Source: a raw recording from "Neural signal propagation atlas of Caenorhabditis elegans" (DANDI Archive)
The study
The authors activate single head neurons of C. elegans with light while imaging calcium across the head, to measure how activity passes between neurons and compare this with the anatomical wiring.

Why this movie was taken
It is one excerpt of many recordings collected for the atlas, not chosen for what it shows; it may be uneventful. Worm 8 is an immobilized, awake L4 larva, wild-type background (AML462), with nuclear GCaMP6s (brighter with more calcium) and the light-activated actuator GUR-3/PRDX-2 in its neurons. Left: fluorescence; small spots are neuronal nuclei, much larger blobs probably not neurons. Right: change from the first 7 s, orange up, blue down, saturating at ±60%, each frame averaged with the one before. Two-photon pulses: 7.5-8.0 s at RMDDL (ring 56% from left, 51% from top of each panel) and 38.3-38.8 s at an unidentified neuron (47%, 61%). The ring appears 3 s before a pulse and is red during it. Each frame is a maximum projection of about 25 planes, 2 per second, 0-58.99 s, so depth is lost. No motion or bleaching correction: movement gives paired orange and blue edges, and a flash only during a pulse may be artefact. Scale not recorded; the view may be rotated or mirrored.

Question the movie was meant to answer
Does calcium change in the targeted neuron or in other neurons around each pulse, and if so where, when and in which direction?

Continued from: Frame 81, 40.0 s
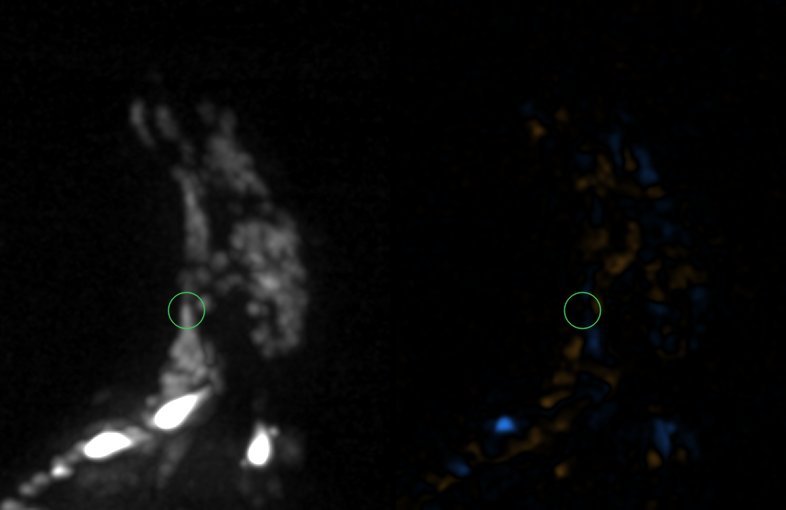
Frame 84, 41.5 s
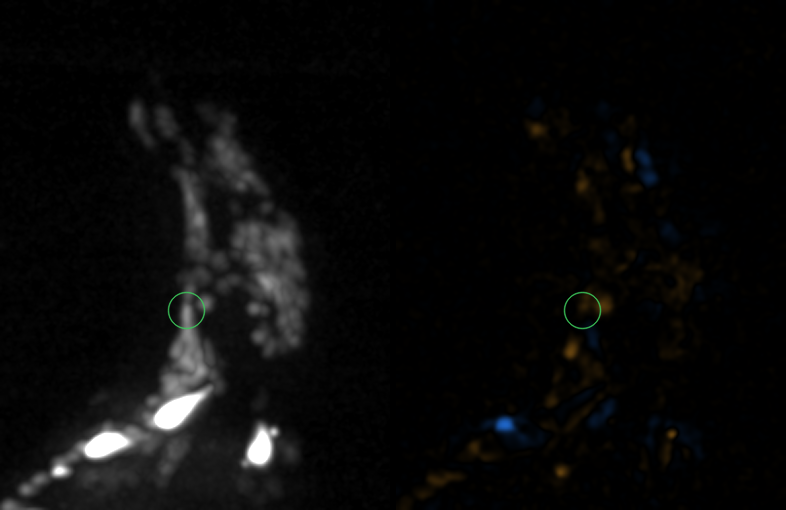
The round nucleus at the second target's edge, facing the thicker band, is probably now gaining calcium in response to the pulse. From its faint trace at 40.0 s, the signal builds through 40.5 and 41.0 s and is clearly stronger at 41.5 s, spreading into the target itself. This gain comes 2 to 3 s after the light, too late to be a flash, and no equal loss appears beside it. A flash, a brief dip and then a slow climb is the same sequence that GUR-3/PRDX-2 stimulation produces in other worms of this study. The rise is still small, so spontaneous activity or a change in depth cannot yet be excluded. Because the nucleus lies at the target's edge, it may be the intended cell, a neighbour caught by the light, or a cell coupled to the target.

The paired changes near the large bodies rearrange as the head moves slightly. RMDDL's gain shrinks to its streak, now about 40% above that region's baseline and slowly declining. A compact spot between the second target and the nearest large body stays raised, but it was already so at 40.0 s. The low spot persists, and the thicker band's weak, diffuse gain gives no clear evidence of signal spread.

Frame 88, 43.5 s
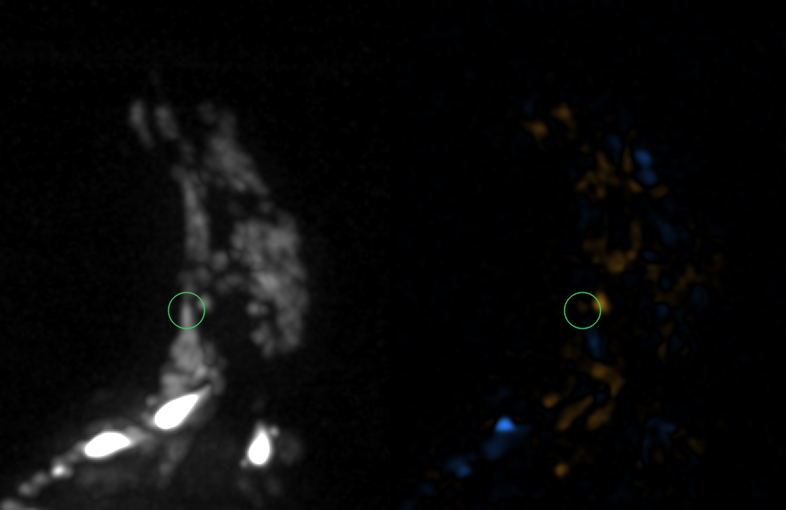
The round nucleus at the second target's edge continues a delayed calcium rise, with head movement superimposed. Its signal holds at 42.0 s, drops at 42.5 s, is strongest at 43.0 s and stays raised at 43.5 s. Nuclear calcium reported by GCaMP6s should not dip and recover this fast, so the swing is probably movement: the beaded row and the strip along the large non-neuronal bodies brighten during the dip, then dim by 43.5 s. The underlying level keeps climbing, however, well beyond anything this nucleus did before the pulse, and no other nucleus in the head rises comparably. That favours slow GUR-3/PRDX-2 drive over displacement, although coupling to the target or coincident spontaneous activity remains possible. The target's centre returns almost to baseline, so the gain seen spreading into it did not last.

RMDDL and cells beside it gain signal again by 43.0 to 43.5 s, while gains also rearrange around the nearest large body, so displacement explains this at least as well as spread from the second target. The compact spot between the second target and that body fades, whereas the low spot persists.

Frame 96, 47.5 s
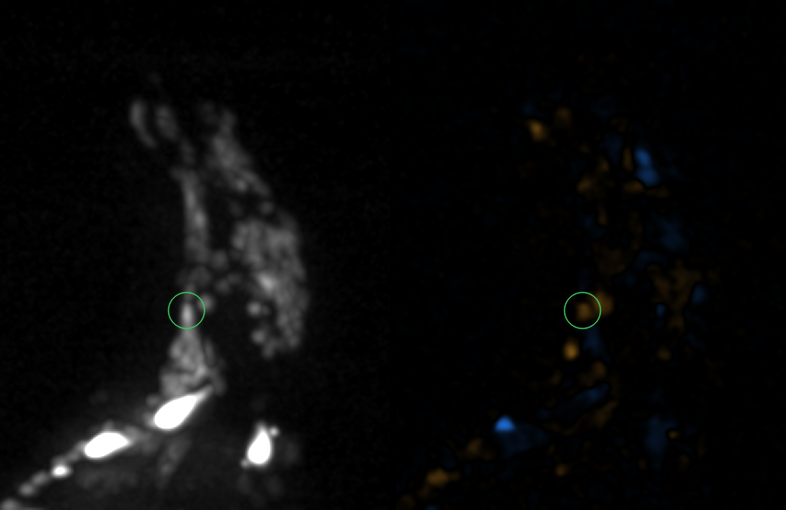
The round nucleus at the second target's edge reaches the peak of a slow calcium transient, probably driven by the pulse. Its signal holds at 44.0 s and is strongest around 44.5 to 45.0 s, about 6 s after the light and roughly 55% above baseline once movement is allowed for. It then weakens by 45.5 to 46.0 s while the surrounding pattern barely changes. A local rise that starts 2 to 3 s after the light and peaks seconds later matches GUR-3/PRDX-2 responses in other worms of this study, so direct drive is more likely than spontaneous activity, though one pulse cannot exclude either that or coupling to the target.

By 47.0 s the head probably shifts again: the beaded row turns from dim to bright, and the gains along the nearest large non-neuronal body shrink or become losses. During this shift the round nucleus fades further, while the target's central nucleus and a compact spot toward the large bodies brighten by 47.5 s. The central nucleus had been edging upward since about 41 s, but its clear step comes 9 s after the pulse and with movement, so it is weak evidence of a response or of spread. RMDDL's gain fades, while the thicker band stays weakly and diffusely raised. The low spot persists.

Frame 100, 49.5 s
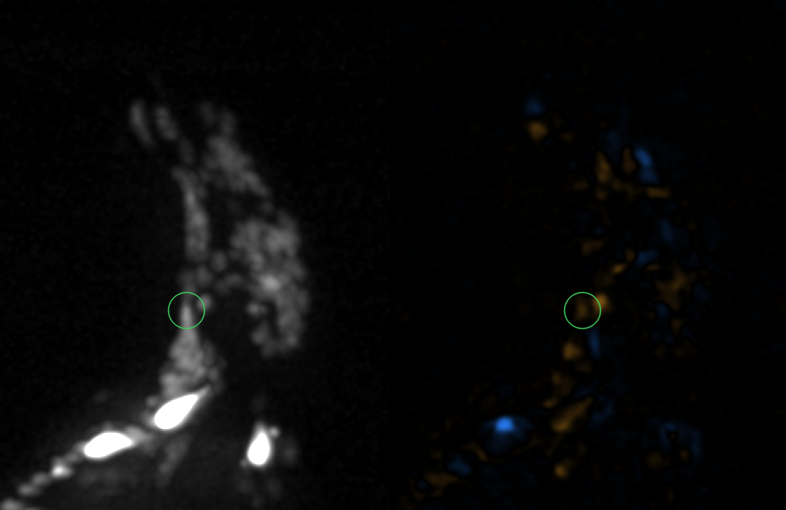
The round nucleus at the second target's edge stays high while its neighbours gain as well. Between 48.0 and 49.5 s its displayed gain shrinks as the head shifts, but it still averages roughly 40% above baseline, so its calcium transient is prolonged rather than over. The target's central nucleus is strong at 48.0 s, and the compact spot toward the large bodies stays high until about 48.5 s; by 49.5 s both are weaker.

Those two gains arrive about 10 s after the light and during movement: the nearest large non-neuronal body turns from loss to gain, and the beaded row turns from mostly bright to mixed. The compact spot in particular follows head movement closely and was raised before the pulse, so displacement explains much of its change. The central nucleus could be showing slow activity of its own or shared with the round nucleus, but its timing does not tie it to the pulse.

RMDDL shows no sustained new rise, the thicker band's weak, diffuse gain persists, and the low spot remains.

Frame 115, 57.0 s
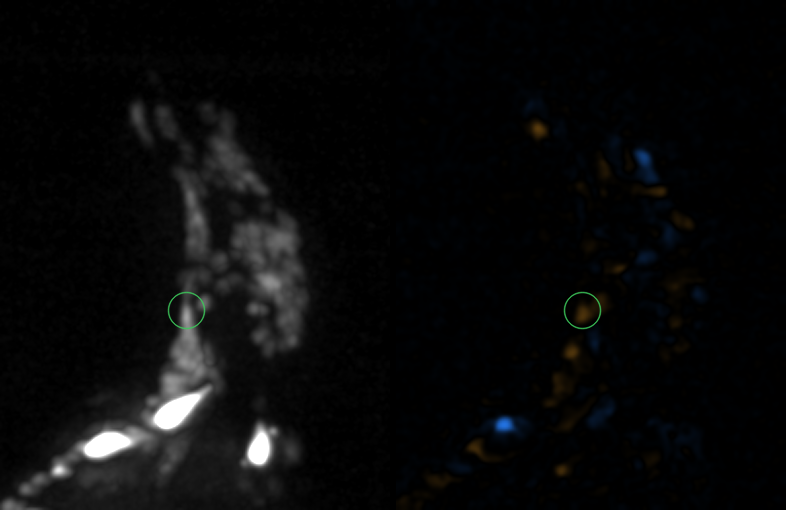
The round nucleus's calcium transient is winding down. Its average gain falls from roughly 40% around 50 s to less than half that by 55 to 57 s, a decline over many seconds that suits calcium being cleared. Movement adds swings to it: the nucleus is clearer at 49.5, 53.0 and 54.5 s, when the nearest large non-neuronal body shows gain, and faint at 52.0 and 56.0 s, when that body shows loss. These fast swaps in step with a non-neuronal body are displacement, but they ride on the slower fall and do not account for it.

The target's central nucleus and the compact spot toward the large bodies stay raised throughout, about 25 to 30% on average, and are clearest near 56.0 s. A slow calcium elevation in the central nucleus is possible, but its clear step came about 9 s after the light and during movement, so it cannot be credited securely to GUR-3/PRDX-2. The compact spot had been creeping up since well before this pulse.

RMDDL as a whole is near baseline, with a weak remnant of its streak. The thicker band's diffuse gain, clearest at 51.0 s, mostly fades by 57.0 s, showing no sustained spread. The low spot persists.

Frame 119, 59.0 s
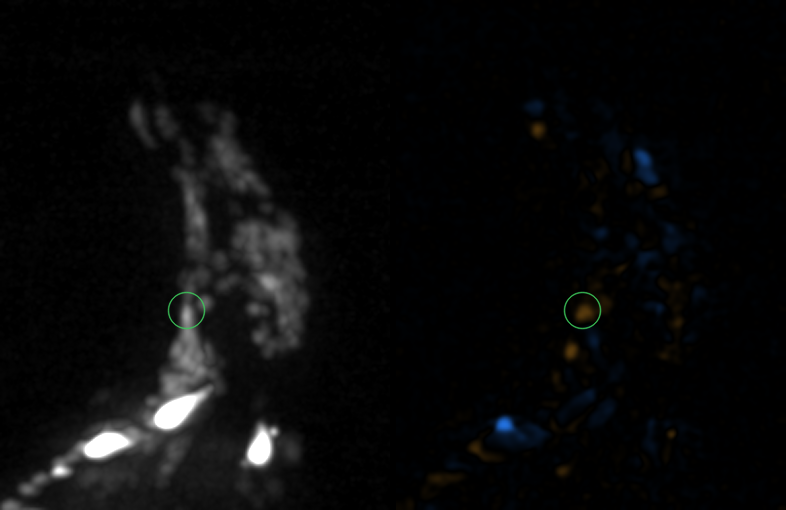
The head makes one more small shift and relaxes, moving signal between neighbouring cells as before. At 57.5 s the nearest large non-neuronal body gains, the beaded row dims, and the round nucleus at the second target's edge strengthens as the central nucleus weakens. By 58.5 s all of these reverse. Beneath these swings the round nucleus has returned most of the way to baseline, about 20 s after the light.

The central nucleus and the compact spot toward the large bodies remain raised at 59.0 s. Slow calcium elevation is possible, but their onset does not tie them to GUR-3/PRDX-2.

RMDDL as a whole ends near baseline, with its streak still about a third above that region's start. The low spot persists, as do a patch in the thicker band that has declined gradually to about half its starting level and a spot toward the probable nose that has risen gradually by about two thirds. Typical nuclei have kept their brightness, so general bleaching does not explain the losses; slow calcium change or a local shift in depth could. Overall, the round nucleus after the second pulse is the clearest likely response, RMDDL's delayed streak after the first is a weaker candidate, and neither pulse produces convincing spread beyond the target's immediate surroundings.

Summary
In this worm's head, neurons signal through synapses, gap junctions and neuropeptides, and nuclear GCaMP6s reports their calcium with a lag. Light acting through GUR-3/PRDX-2 should depolarize the target and raise its calcium; in three other worms of this study, stimulated nuclei flash with the pulse, dip, then rise from 1.5 to 3 s later and stay high for tens of seconds. After the first pulse (7.5-8.0 s), RMDDL's peak at 8.0 s was mostly pulse light. A narrow part of RMDDL, or a dim cell overlapping it, then gained signal from about 10.5 s, averaged some 75% above its dim baseline from 13 to 19 s, and slowly declined to about a third above it by 59 s. Broad gains beside RMDDL at 24.5, 29.0 and 34.5 s coincided with head shifts, so joint neural activation there is unlikely. After the second pulse (38.3-38.8 s), a round nucleus at the target's edge flashed at 38.5-39.0 s, dipped by 40.0 s, climbed from about 41 s to roughly 55% above baseline at 43-45 s, and had mostly subsided by 55-59 s. Head movement added fast swings. The target's central nucleus edged up, stepped higher at 47.5 s and stayed raised. Throughout, small head shifts moved both bands and the large non-neuronal bodies together.

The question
The clearest likely response is a calcium rise in the round nucleus beside the second target, starting 2 to 3 s after the light and peaking at about 6 s. It is by far the largest change of any nucleus at that time, and displacement cannot account for it. Because it sits at the edge of the aim, it may be the intended cell, a neighbour caught by the light, or a cell coupled to the target. At RMDDL the whole nucleus rises only slightly (about 17% at 9-11.5 s against 8% before the pulse), but the delayed streak has the timing of a direct response; confidence is moderate, because it is narrow and dim and a change in depth is possible. The second target's central nucleus rises clearly only 9 s after the pulse and cannot be securely tied to it. No distant neuron shows a convincing time-locked rise or fall. Weak spread cannot be excluded, because movement and overlapping depths could hide it.

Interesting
1. A small spot beside the large body next to the beaded row loses about 70% of its signal, smoothly and with a time constant near 11 s, from the first frame on. The fall begins before any pulse, and typical nuclei do not bleach. It could be a neuron leaving a spontaneously active state. Confidence is high that the loss is real, moderate to low that it is calcium. Tracking the nucleus in 3D beside a calcium-insensitive red marker, with unstimulated controls, would test this.

2. The round nucleus and the second target's central nucleus are both raised after the pulse, but the round one leads by several seconds. Direct drive of one cell with slow activation of its neighbour is possible; confidence is low. Repeated pulses aimed at each nucleus with sham trials, then gap-junction or synaptic mutants, would test this. The compact spot toward the large bodies was already rising before this pulse and follows head movement, so it is a poor candidate for coupling.

3. A patch in the thicker band toward the probable nose declines gradually from about 13 s to half its starting level, while a spot in the thinner band toward the probable nose rises from about 21 s to two thirds above its start. These opposite drifts run across both pulses, so slow spontaneous calcium changes or local shifts in depth are more likely than responses or bleaching; confidence is low. Motion-corrected, longer recordings and a GFP control would separate these.

